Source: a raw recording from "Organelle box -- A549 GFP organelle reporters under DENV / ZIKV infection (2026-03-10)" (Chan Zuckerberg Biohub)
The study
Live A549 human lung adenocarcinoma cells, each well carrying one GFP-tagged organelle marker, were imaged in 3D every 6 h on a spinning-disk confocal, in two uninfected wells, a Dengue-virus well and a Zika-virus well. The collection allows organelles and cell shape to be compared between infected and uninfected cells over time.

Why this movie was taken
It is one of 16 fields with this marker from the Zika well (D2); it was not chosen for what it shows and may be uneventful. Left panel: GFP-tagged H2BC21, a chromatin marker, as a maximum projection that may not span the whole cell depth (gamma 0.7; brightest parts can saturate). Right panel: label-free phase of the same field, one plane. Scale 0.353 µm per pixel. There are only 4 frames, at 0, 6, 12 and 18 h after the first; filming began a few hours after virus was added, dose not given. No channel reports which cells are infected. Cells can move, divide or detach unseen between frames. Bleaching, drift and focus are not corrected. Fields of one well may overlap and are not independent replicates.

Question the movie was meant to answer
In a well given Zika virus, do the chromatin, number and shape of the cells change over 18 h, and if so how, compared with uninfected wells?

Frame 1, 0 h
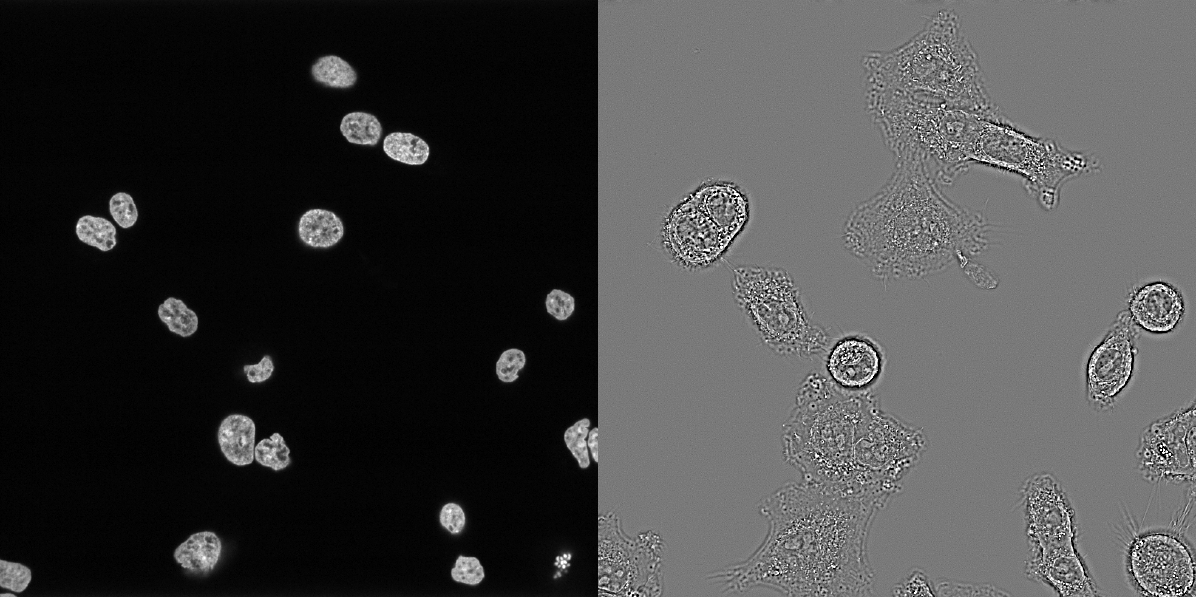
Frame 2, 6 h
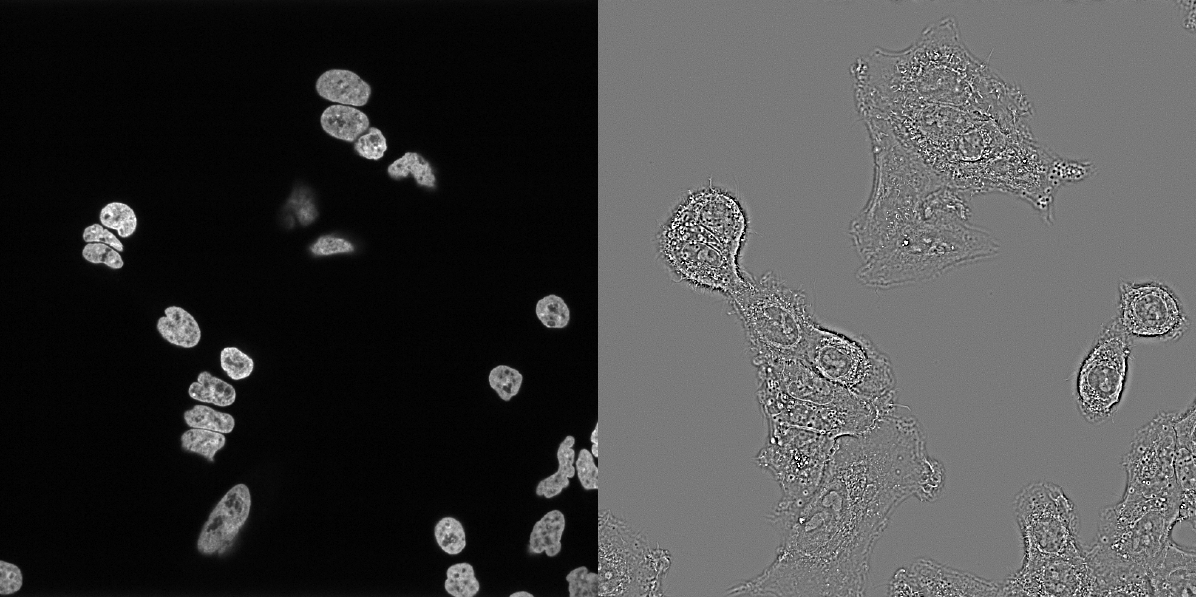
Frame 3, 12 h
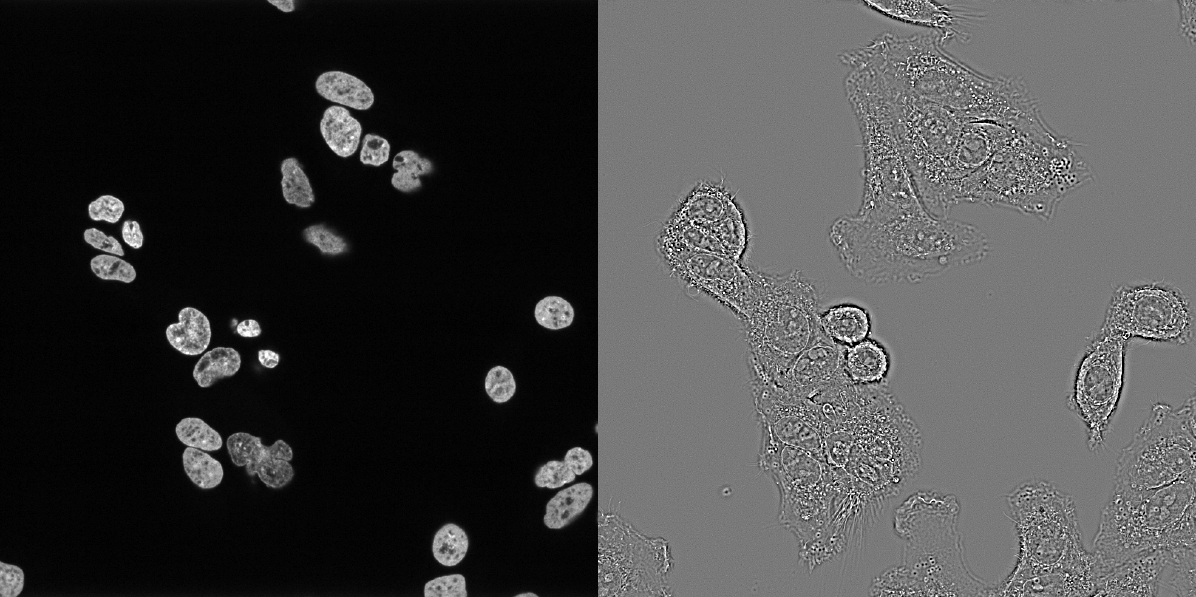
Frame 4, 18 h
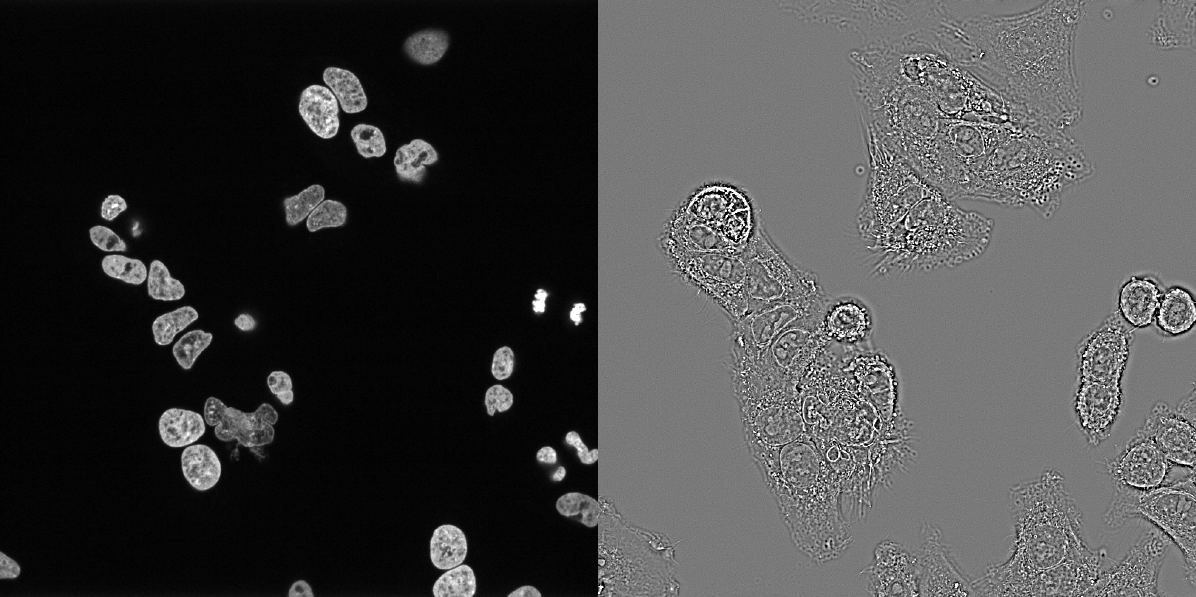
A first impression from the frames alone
Fine chromatin strands lie outside the boundary of the multilobed nucleus. Seen: at 18 h thin, faint H2BC21-positive filaments and tufts extend beyond the nuclear rim on the lower side, toward the region where the cell had drawn back. They are not evident at 12 h, though the close-up crops that edge. Known: histone-positive material outside the rim can come from chromatin herniating through a ruptured envelope, torn anaphase bridges, or chromatin pulled by cytoskeletal force. Inference: the envelope is probably open or drawn out there, exposing DNA to cytosolic sensors such as cGAS. A Zika link cannot be tested here.

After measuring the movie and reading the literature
Wispy chromatin hangs from one misshapen nucleus
In one cell from a Zika-treated well, a many-lobed nucleus had two faint, thread-like tufts of chromatin outside its edge at 18 h, one of them lying within a small round sac-like outline, which looks like a local herniation of the nucleus but was neither tested for rupture nor linked to the virus.

What could not be tested comes first: whether the envelope is open, whether lamin or cGAS is involved, and whether this cell was infected. There is no marker, z-stack or finer time series for any of these.

What is seen, in 1 nucleus: at 18 h two thread-like tufts of H2BC21 signal lie outside the rim of a many-lobed nucleus, peaking at grey 86 and 93 over a background of 5 ± 1.5, at roughly a third to two fifths of nuclear intensity. One joins the rim by a neck about 1 µm wide; the other fans out. The first reader called them absent at 12 h, but a faint stub is already there.

The phase panel adds that 75-91% of the first tuft lies inside a round outline about 4.6 µm across. Over 24 frames a ring search listed four other extranuclear rings, none with GFP above background. A chromatin-poor bleb, still or again enclosed, is the simplest reading, and for this tuft it argues against open exposure to cytosolic sensors. It remains an inference: the ring was noticed because of the tuft, phase is one plane, and GFP is a projection. The second tuft has no ring.

Could processing make this? Resizing and gamma make faint signal more visible but do not create branched strands with a neck. Projection could place strands from another depth beside the nucleus or join a separate fragment to it, so attachment is likely, not shown. Bleaching would only dim the signal.

The cause is untested. The nucleus turned from smooth to lobed between 6 and 12 h, when a failed mitosis could have passed unfilmed. I had read its steady total GFP as a sign that it did not divide; that is withdrawn, because neighbours' totals rose about 40% in 6 h. A mitotic remnant therefore stays a serious rival at about 20%, against about 70% for herniation.

In 0 of 5 other movies was there a clear repeat. Two Zika fields held weak resemblances, one in a dying cell; three uninfected fields held none, though they show lobed dim nuclei, micronuclei and faint dots. These were judged by eye and unblinded, from one Zika well, so nothing is claimed about Zika.

The nearest known result is the depletion of H2B in nuclear blebs of live HT1080 cells (PMC13060922). Thin chromatin streams (PMC12341634) and herniation at weak sites (PMC7529418) are also known. What is left is the branched form in one A549 nucleus: a new case of a known kind, of modest interest.

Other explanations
1. Mitotic remnant (lagging arms, torn bridge, tethered micronucleus), about 20%. For: lobing arose in an unfilmed 6 h gap; a stub exists at 12 h. Against: tufts enlarge later in an interphase-looking nucleus; no sister nucleus below. Not excluded.
2. Early cell death, about 6%. For: one dying cell in ZIKV_15 has a lobed dim nucleus with fine threads. Against: this cell is spread and attached with fine nuclear texture at 18 h; its later fate is unseen.
3. Haze, neighbour or projection, about 4%. Against: sharp strands and a neck reaching the rim; no neighbour lies below. A projection could still make strands at another depth look outside the outline when they lie above or below it, or make a separate fragment look attached.
4. Cytoskeletal pulling: can accompany 1 or the herniation. Streaks like retraction fibres lie on that side; force not measured.
5. Zika effect: not testable (no infection marker, one Zika well, one clear nucleus).

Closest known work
Nearest: PMC13060922 (opened, passages): H2B-mCherry in nuclear blebs is about 0.58 of the body in HT1080. Same: H2B-poor herniation in a live cancer line. Differs: blebs, with no thread-like tufts in the passages read, no virus. Left as new: the branched, thread-like form in one A549 nucleus, with a phase ring around one tuft.
PMC13761373 (opened): blebs in MEFs usually form within 12 h of mitosis and before rupture. Differs: NLS-GFP, other cells.
PMC7529418 (opened): review; chromatin herniation where lamin is lacking, with HIV-1 Vpr.
PMC12341634 (opened): herniated chromatin streams up to several microns in mouse embryonic neurons, by electron microscopy; fixed tissue.
PMC13672370 (opened): mitotic slippage gives deformed nuclei, live mCherry-H2B; no tufts in the passages read.
PMC5180086 and PMC5303270 (opened): Zika-associated mitotic faults in neural progenitors, HeLa and microglial cells; not A549 interphase tufts.
Not opened: PMC12583611, PMC7354628, PMC5472572.

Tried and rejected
Went against or limited my reading:
- Stub at 12 h, so the strands are not wholly new at 18 h.
- Total projected GFP rejected as a DNA measure: two neighbours rose about 40% in 6 h.
- Tuft overlap with the ring falls from 91% to 75-78% at the larger panel offsets; tuft 2 has no ring.
- My chance-overlap figure (0.002 of the perinuclear band) is not used: the band mask removed most of the tuft's own surroundings.
- The dim-lobed-nucleus counter missed the main nucleus, probably because it merged with a neighbour; it failed its positive control, so I give no rate for such nuclei.
- The ring search covers radii of 4.5-7.5 px only and missed a smaller ring seen by eye at 12 h.
- The faint-signal detector found both tufts and the stub, but most other hits were dim nuclei, haze, mitoses or micronuclei, so raw counts were not compared. Segmented nucleus-frames (about 302 Zika, 321 uninfected) repeat the same cells.
- Faint dots beside a dim paired nucleus in uninfected1_5 show that weak extranuclear H2BC21 signal also occurs without virus, though punctate.
- Registration in a check stopped early; redone in a check.

